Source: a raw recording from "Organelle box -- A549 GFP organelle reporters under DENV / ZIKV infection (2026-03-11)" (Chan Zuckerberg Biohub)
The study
Live A549 human lung adenocarcinoma cells, each well carrying one GFP-tagged organelle marker, were imaged in 3D every 6 hours on a spinning-disk confocal in two uninfected wells, a Dengue-virus well and a Zika-virus well. The collection allows organelle appearance to be compared with and without infection.

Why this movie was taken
It is one uninfected control field, from well B2, among 17 uninfected, 9 Dengue and 9 Zika fields with this marker. No virus was added. Left panel: GFP-tagged LAMP1, a lysosome marker, as a maximum projection that may not span the whole cell depth, shown with gamma 0.7; the brightest parts can saturate. Right panel: label-free phase of the same field, one plane. Scale 0.353 µm per pixel. There are only 4 frames, at 0, 6, 12 and 18 h after the first frame; cells can move, divide or detach unseen between them. No correction for bleaching, drift or focus was added. The field was not chosen for its content and may be uneventful.

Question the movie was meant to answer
In uninfected cells, what do the LAMP1 signal and the cells' number, shape and position look like over 18 h, and does anything change, as a baseline for the infected wells?

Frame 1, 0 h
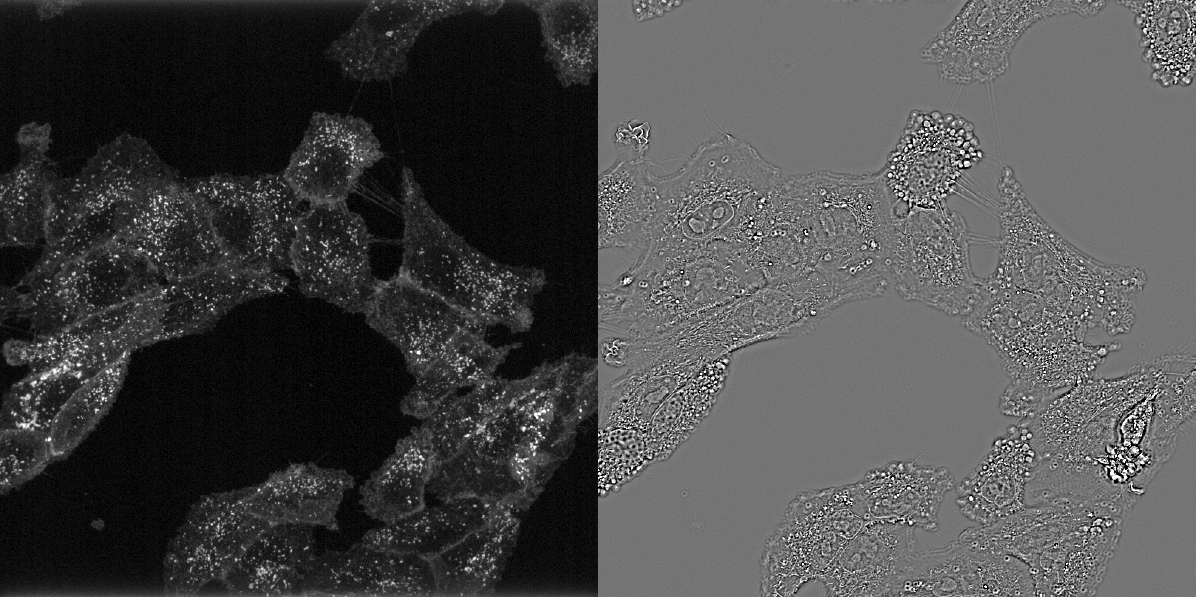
These A549 cells are adherent, epithelial-derived lung carcinoma cells that spread on the substrate, keep contacts with neighbours and divide roughly once a day in culture. LAMP1 is a heavily glycosylated protein of the lysosomal and late endosomal membrane. Newly made LAMP1 reaches lysosomes from the Golgi, partly by way of the plasma membrane (PMC13193097), and motors carry the organelles along microtubules between the perinuclear region and the periphery. With no virus added, this field asks how much lysosomes, cell number and cell position vary on their own, so that changes in the Dengue and Zika wells can be judged.

At the start, the cells form a loose, subconfluent network around a large cell-free gap. LAMP1 sits in many separate puncta scattered through the cytoplasm, denser beside some nuclei and largely absent over them, so the lysosomal pool is dispersed rather than collapsed. A few cells also hold larger clumps or ring-like vesicles. A fainter signal outlines cell edges and contacts, probably a plasma membrane fraction raised by expression of the tagged protein. Fine LAMP1-positive threads bridge neighbouring cells; they could be retraction fibres or nanotube-like bridges. Most cells are flat, but several are compact with knobbly, refractile margins, most strikingly one at the top of the network, perhaps blebbing under stress or poorly spread. On the right-hand group lies a strongly refractile spindle-shaped body with a lumpy mass beside it, possibly a dying or detaching cell and its fragments. One frame cannot decide these cases.

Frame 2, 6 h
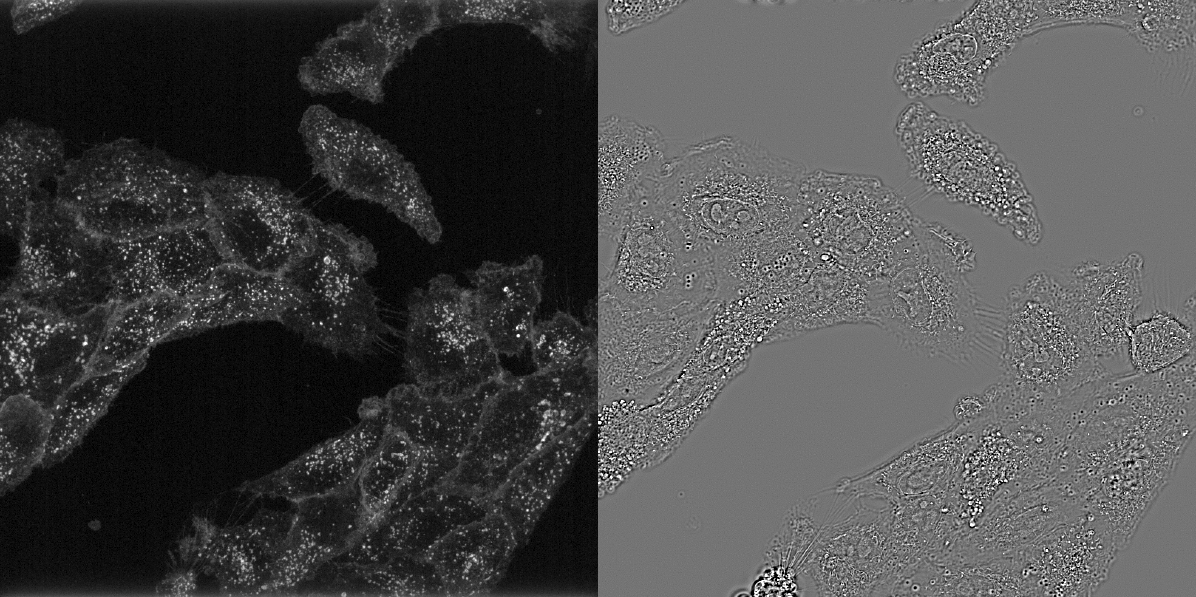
The A549 network rearranges by migration. The chain of cells over the gap has parted, and thin LAMP1-positive fibres now span a break of about 11 µm between its two sides. Their parallel, taut look fits retraction fibres, membrane tethers left as adherent edges pull back. Meanwhile the lower cells, separated by clefts at 0 h, have joined into a more continuous sheet with LAMP1-outlined contacts. Contacts are therefore being both lost and made without virus.

The knobbly compact cell is no longer seen in that form. An elongated cell, isolated except for fibres to the left group, now lies nearby and may be the same cell respread, but six hours is too long to be sure. Other cells are thick or rounded instead: one domed beside the right-hand group, and one lumpy, strongly refractile body at the foot of the lower sheet, tethered by fibres, which could be a rounding, detaching or dying cell. The refractile mass on the right-hand group has gone, leaving only granules at that place.

Lysosomes remain dispersed puncta, clustered beside nuclei in several cells. A few cells show larger LAMP1 rings about 2–3 µm across, membranes around an unlabelled lumen, probably swollen late endosomes or lysosomes after fusion or uptake; similar clumps and ring-like forms were present at 0 h, so this is not clearly a new change. Such vesicles in an uninfected well cannot alone indicate infection.

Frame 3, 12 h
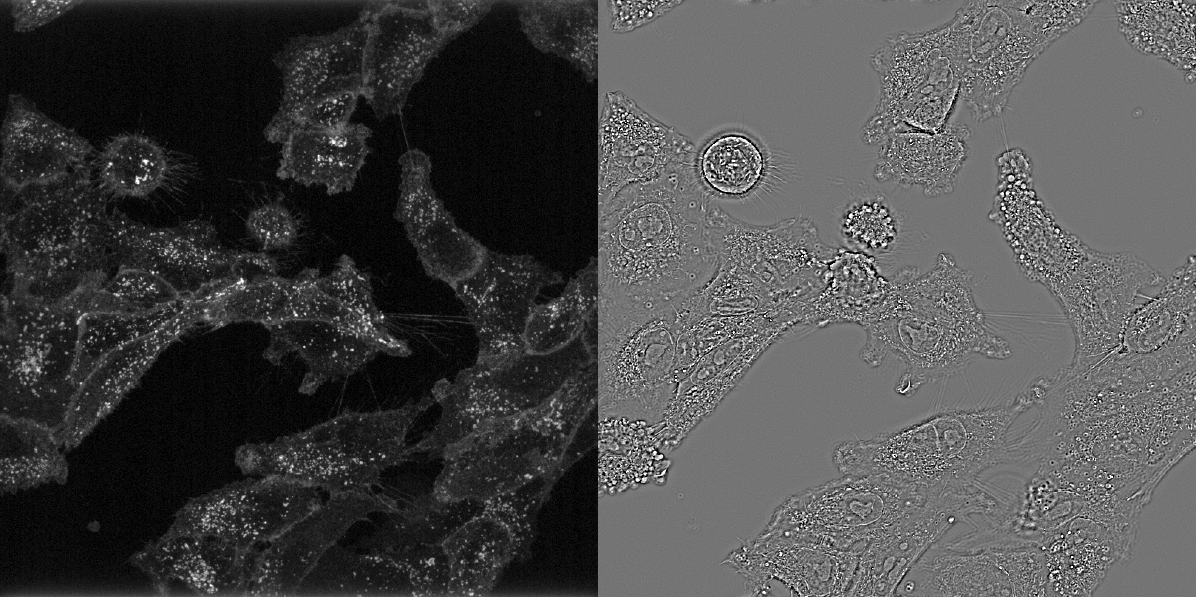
The network keeps remodelling, and two cells have rounded up beside the left group. The larger is smooth and spherical, about 20 µm across, with fine LAMP1-positive fibres radiating onto the substrate and its lysosomes gathered into a few bright clumps. This fits mitotic rounding, in which adherent cells commonly stay tethered by retraction fibres, but interphase cells losing adhesion also round up and leave such fibres (PMC10165398), so without a chromosome marker mitosis is only probable. The smaller is knobbly and beaded, so blebbing, stress or rounding around division are all possible. Just beneath it a third, ruffled and refractile body stands above the central cells.

Migration continues: the central break has widened from about 11 to 30 µm and its tethers are longer, supporting retraction fibres. Clefts crossed by similar fibres have reopened in the lower sheet, so its joining at 6 h was reversible. The isolated elongated cell has left its position; it may be the knobbly cell now joined to the right-hand group, or the small square cell now joined to the upper group, which lies nearer. That square cell meets its neighbour along a raised, refractile border, and both hold bright LAMP1 clusters; recently divided sisters would look like this, but so would two cells that have just met.

In spread cells, lysosomes remain dispersed or juxtanuclear puncta, with no general collapse or swelling. The brighter clusters in the central cells probably partly reflect cell overlap in the projection.

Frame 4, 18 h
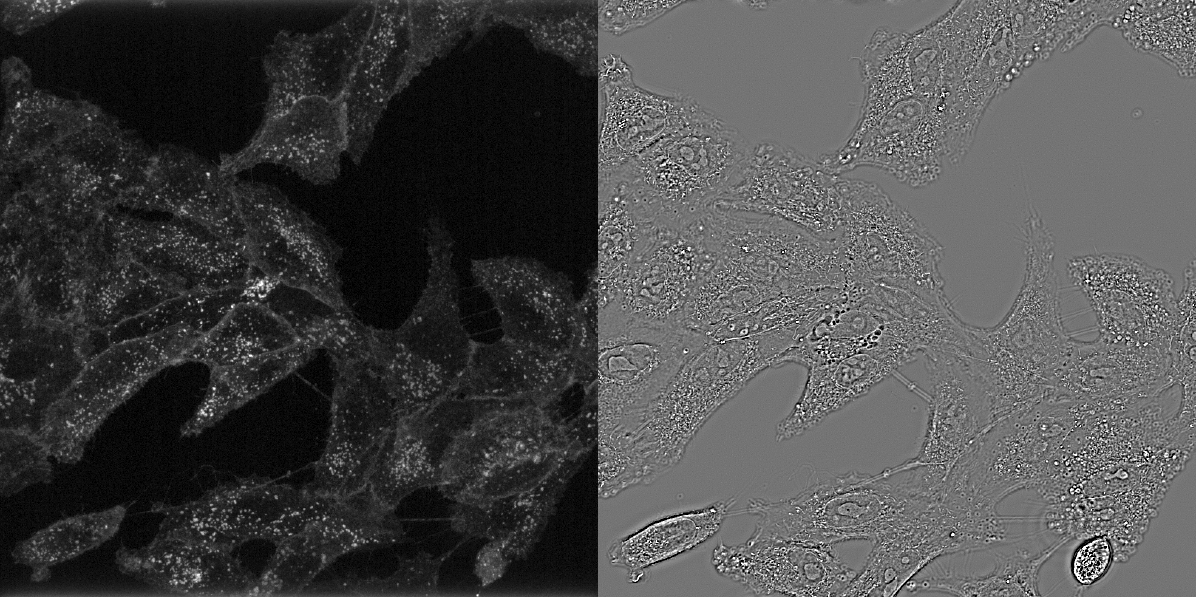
The A549 network closes its central break: cells from the left and right groups now meet in a continuous bridge, and the upper group touches the left one through a pointed process. Motile cells probably advanced from both sides and rebuilt contacts, now marked by LAMP1-outlined borders. Fine fibres still span the remaining gaps. Cells now cover about 68% of the field, against 61% at 12 h.

Neither rounded cell remains at its 12 h site, where flat cells now form a fuller sheet. Respreading after mitosis would explain this for the larger cell, but so would respreading without division, migration or detachment, and no daughters can be assigned. Two other compact, refractile cells appear near the lower edge. The elongated one keeps a visible nuclear outline, so it is more likely a thick, partly spread cell than a mitotic one; the oval one shows mostly diffuse LAMP1, and rounding, partial detachment or stress are possible.

Lysosomes remain dispersed or juxtanuclear puncta, with one dense cluster in the central group but no field-wide collapse or swelling. Their puncta are dimmer, with LAMP1 signal per cell area about a tenth lower than at 12 h, while the field's summed signal hardly changes. Spreading of a similar pool over more cell area could contribute, as could bleaching or focus. Over 18 h, this uninfected baseline therefore includes substantial turnover of shape, position and contacts, while overall lysosomal organisation persists.

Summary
A549 cells hold their position through adhesion to the substrate and to neighbours, and move by extending some edges while retracting others. Their lysosomes, marked by LAMP1, are distributed along microtubules by motors. At 0 h the cells formed a loose network around a gap, with LAMP1 in scattered puncta and faintly at cell edges. By 6 h the central chain had parted, leaving LAMP1-positive tethers, while the lower cells had closed up into a sheet. By 12 h the break had widened from about 11 to 30 µm, clefts had reopened in the lower sheet, and two cells had rounded up. The larger, smooth one was probably mitotic. By 18 h cells again bridged the break, the rounded cells were gone from their sites, and two other compact cells lay near the lower edge. Compact, knobbly or refractile cells were present in every frame, so they belong to the uninfected baseline. Lysosomes in spread cells stayed dispersed or juxtanuclear throughout. The network was therefore dynamic, while its lysosomal organisation was broadly stable.

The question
The movie answers this partly. All four frames show punctate LAMP1 spread through the cytoplasm or clustered beside nuclei, without a field-wide collapse or swelling. LAMP1 signal per cell area falls at every step, to about three quarters of its starting value, and the brightest puncta fade most. The three other uninfected fields examined, from both wells, also end 13–21% lower with dimmer bright puncta, so dimming without virus is part of the baseline. Because the summed signal in this field stays nearly constant while cell cover rises, spreading over more area may contribute; bleaching or focus could too. Shape and position clearly change: the network opens at 6 and 12 h and reconnects by 18 h. Cells cover about 53, 57, 61 and 68% of the field in turn, and cover rises in all three other fields. This fits proliferation, but spreading and migration across the field edge could also contribute. No division was seen and no reliable cell count was made. One field at six-hour intervals cannot define normal variation, and fields of one well are not independent.

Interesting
First, the smooth rounded cell at 12 h holds its LAMP1 in a few bright clumps, unlike its spread neighbours. In U2OS cells, individual lysosomes are larger in mitosis (PMC8909281), which might contribute, though projection through a thicker cell also concentrates signal, and interphase cells losing adhesion can round with similar fibres (PMC10165398). Confidence is moderate to low. A chromosome marker, minute-scale imaging and 3D lysosome counts would test it.

Second, a refractile, ruffled body in the central group at 12 h is followed at 18 h by a dense LAMP1 cluster in nearly the same place. A cell may be digesting engulfed material or macropinocytic fluid, but overlapping cells could look alike. The most conspicuous dark round bodies at 18 h do not support digestion: they lie beside the nucleus of an adjoining cell, mostly 10–25 µm from the cluster, and carry no LAMP1 above their surroundings, so they may be lipid droplets or other unlabelled vacuoles. Confidence is low. Labelled dextran, a pH-sensitive dye, a lipid stain and the full z-stack would distinguish these.

Third, LAMP1-positive fibres mark gaps before and after contacts change. They are probably retraction fibres carrying plasma membrane LAMP1, and might guide cells back together. In other cells, daughters respread along retraction fibres after division (PMC7614879), but guidance between separated neighbours is a guess here. Confidence is moderate for their identity and low for guidance. Surface LAMP1 staining, actin imaging and laser cutting of fibres would test both.

